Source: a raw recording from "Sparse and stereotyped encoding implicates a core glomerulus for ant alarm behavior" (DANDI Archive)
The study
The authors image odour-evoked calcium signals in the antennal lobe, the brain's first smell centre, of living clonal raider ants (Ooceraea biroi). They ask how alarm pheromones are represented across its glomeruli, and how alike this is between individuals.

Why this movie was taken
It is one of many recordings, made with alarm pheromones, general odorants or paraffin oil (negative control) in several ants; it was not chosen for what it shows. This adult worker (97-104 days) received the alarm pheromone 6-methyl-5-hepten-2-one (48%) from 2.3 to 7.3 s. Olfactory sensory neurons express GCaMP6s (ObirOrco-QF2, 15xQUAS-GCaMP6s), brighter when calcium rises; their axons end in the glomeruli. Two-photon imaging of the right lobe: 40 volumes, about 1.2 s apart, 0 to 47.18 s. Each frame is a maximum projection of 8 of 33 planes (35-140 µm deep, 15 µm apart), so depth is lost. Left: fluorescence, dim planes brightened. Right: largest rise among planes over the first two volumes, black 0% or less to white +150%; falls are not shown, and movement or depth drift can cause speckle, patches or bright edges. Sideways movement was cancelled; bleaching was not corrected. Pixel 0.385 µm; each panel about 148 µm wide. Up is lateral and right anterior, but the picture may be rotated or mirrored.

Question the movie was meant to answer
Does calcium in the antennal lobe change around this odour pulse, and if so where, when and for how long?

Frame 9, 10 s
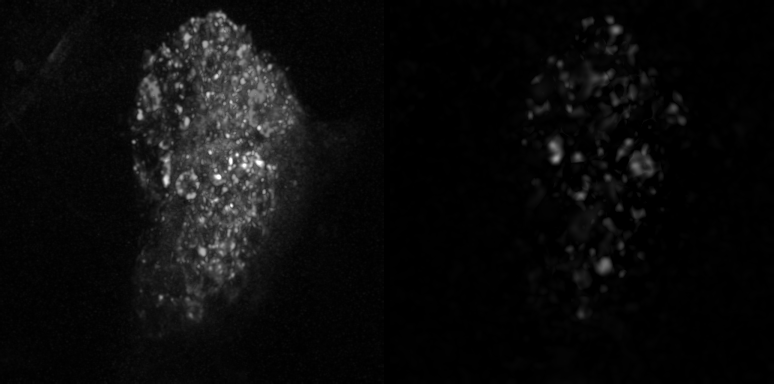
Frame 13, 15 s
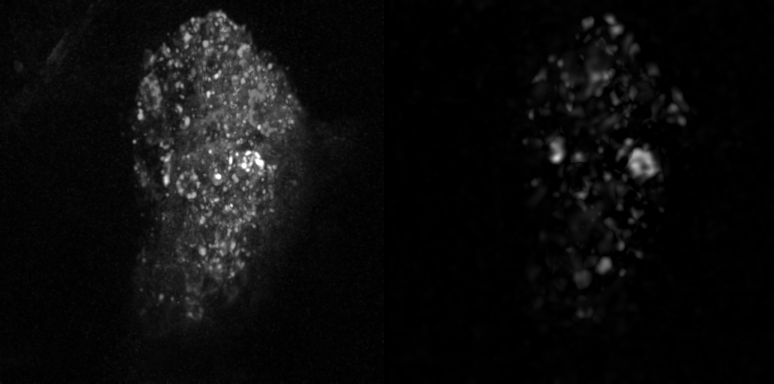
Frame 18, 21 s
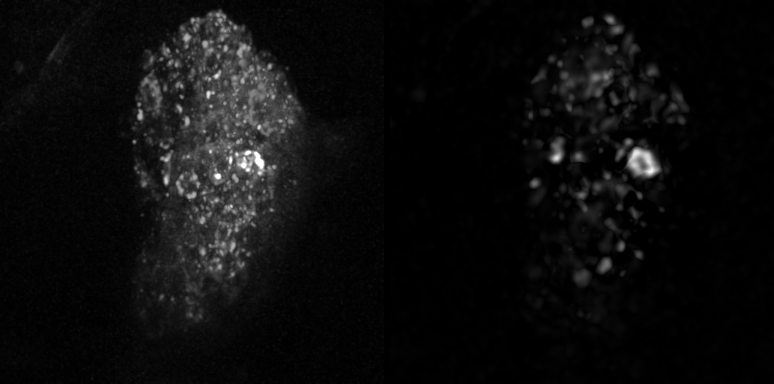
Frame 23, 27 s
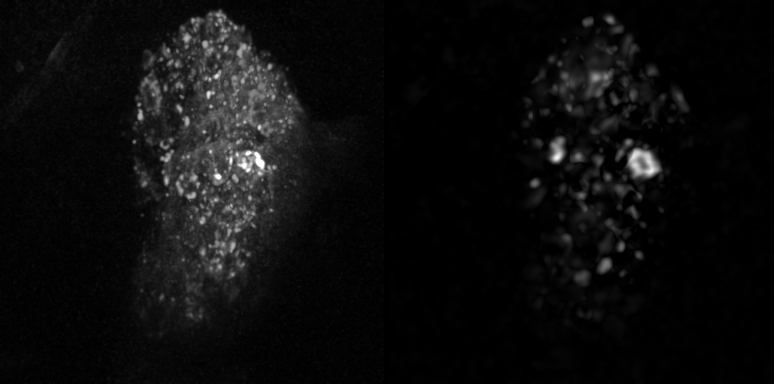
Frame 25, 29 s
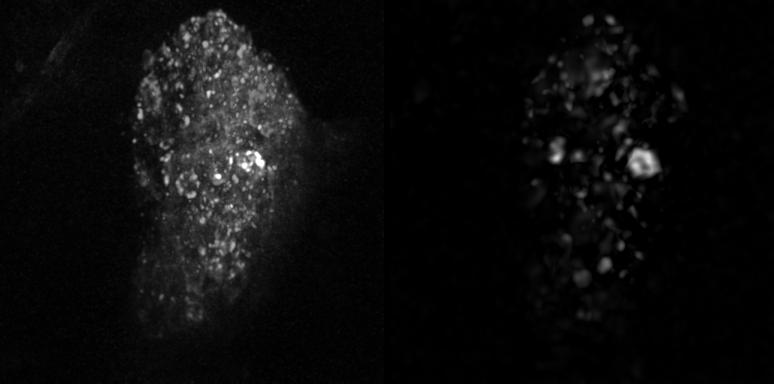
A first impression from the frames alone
One sensory input starts only after the pulse ends, climbs for over ten seconds, then holds its calcium to the end. Seen: the area is weak at 8 s, clear at 10-12 s, near its maximum by 21-25 s and still high at 47 s. The same puncta brighten in the fluorescence. Known: GCaMP6s fades within seconds once calcium falls, so the indicator alone cannot sustain this. The notes report the same site and delay in a second ketone recording of this ant, and a faster glomerulus in other ants. Inference: a slowly activating and deactivating receptor, ketone retained in the sensillum, or slow loss of presynaptic inhibition could act as a long memory of a brief alarm pulse. An off-response is also possible.

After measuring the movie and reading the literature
Slow, lingering smell signal after alarm odour pulse
In all four recordings from three ants, one spot in the smell centre began to brighten at about the end of a five-second puff of an alarm odour, took about ten more seconds to near its peak and was still raised at the end, while in two of the ants a different spot responded at once and then faded.

What could not be tested comes first. No movie measures odour at the antenna, varies the pulse or gives paraffin oil, so the cause is open, and "memory" is not supported by anything here. In this ant no clear prompt site shows when odour arrived.

What is seen: one patch of receptor axon terminals brightens late and for long in 4 of 4 ketone trials from 3 ants. In this movie it was flat through 7.3 s, up 15% at 8.5 s, past half its rise at about 13 s and 90% at about 19 s, and kept 89% of its peak at the end. The same puncta brighten in place. A fixed detector over whole lobes found exactly one such site in each ketone movie and none in the isopropanol or hexanol movies (0 of 2). The raw onset step exceeded all 178-186 other patches in every ketone movie.

In 2 of 3 ants a lateral site passes half-maximum by 4.8 s and returns to baseline by the end, and lies at a similar offset from the slow site (29.7 and 31.4 µm). In those ants odour arrived early and the indicator could fall, so indicator decay alone does not explain the slow site.

What went against it: the start fits at 5.5-6.7 s and the archive timing allows the pulse to end near 8 s, so "only after the pulse" should read "about the end of the pulse". The near-full hold is seen in this ant only; the other two end at 43 and 63% of peak.

Could the processing have made it? The movie projects 8 planes 15 µm apart, so a glomerulus drifting in depth can brighten. Drift is present and correlates 0.73-0.94 with the slow traces; removing it leaves an exceptional step in 3 of 4 movies and none in 15993354. In 15992529 the site's pattern is barely visible at baseline. Yet in 15992463, when focus returns, the site is still +84% against 59% at most elsewhere, and drift would not pick one site at one time only with this ketone. Drift probably shapes amplitude, not the event.

Inference: continued drive of the receptor neurons fits best, whether by slow kinetics or lingering ketone; an off-response is less likely, with no clear dip during the pulse.

Nearest known: slower ketone decay in the same ant line (PMC11265976), and off and prolonged receptor-axon responses in flies (PMC5960692). The late onset with a rise of tens of seconds, repeated across ants, was not found in print, but the source paper could not be opened.

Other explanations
1. Lingering odour in tubing or on the antenna as sole cause: about 30%. For: high dose, no odour measurement, late lateral onset in this ant. Against: in 2 of 2 ants with a prompt site, that site returns to baseline. Not excluded, since a receptor of higher affinity could keep responding to traces, but it would then be expected to start early, not late.
2. True off-response or release from presynaptic inhibition: about 15%. For: onset near pulse end. Against: no clear dip during the pulse (-0.05 to +0.03), 10-s climb. Pulse length not varied.
3. Slow calcium removal or GCaMP6s alone: about 5%; does not explain the late climb.
4. Depth drift moving a glomerulus into one of the planes 15 µm apart: about 6% as main cause, though it probably shapes amplitudes. For: drift correlation 0.73-0.94, regression abolishes the step in 1 of 4, poor baseline pattern in 15992529. Against: one site only in 4 of 4, none in 2 other-odour movies; focus-matched frames in 15992463 still give +84% at the site against 59% elsewhere at most.
5. Spontaneous activity: under 3%. A spot here at (x 231, y 128) shows one transient from frame 24 on and is absent in 15993354.

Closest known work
Nearest opened: PMC11265976, same group, line and method; 3-hexanone responses in PGb decline more slowly in old ants. Same: slow decay to a ketone. Differs: its listed odour panel lacks 6-methyl-5-hepten-2-one, and the passages read describe no late onset.
PMC5960692 (opened): fly receptor axons show on, off and prolonged calcium responses (medians 25, 44, 27%). Differs: most positive responses back to baseline within the recording; post-odour patterns neither odour-specific nor reproducible.
PMC2841603 (opened): Camponotus projection neurons, some maxima several hundred ms after the stimulus, return over several seconds. Differs: second-order neurons, far shorter.
PMC9941220 (opened): no mention of 6-methyl-5-hepten-2-one.
PMC6581506 (opening only): fly receptor axon calcium sustained on long time scales. PMC6208657 (opening only): cockroach ON and OFF receptor neurons.
PMC10334690: not opened.
Left as new: a late, slow rise lasting tens of seconds at one site, repeated in 4 of 4 ketone trials, beside a prompt site in 2 of 3 ants.

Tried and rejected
Sideways motion (residual at most 0.5 px); repeated frames (none); lobe-wide brightening (surround falls 10-11% in this ant, but rises in 15992463); rise-panel saturation (none at the site here, 13% in 15992463). The early "marginal patch" here was rejected as a prompt reference: only about 5-20% and its blobs change shape. Drift regression gave a mixed result (3 of 4 survive); the components may themselves contain odour signal, so it neither proves nor excludes drift. Recovery of the site between this ant's two trials is untestable: display contrast is set per movie and trial order is unknown. The hexanol ant was not aligned; the whole-lobe detector found no such site there.

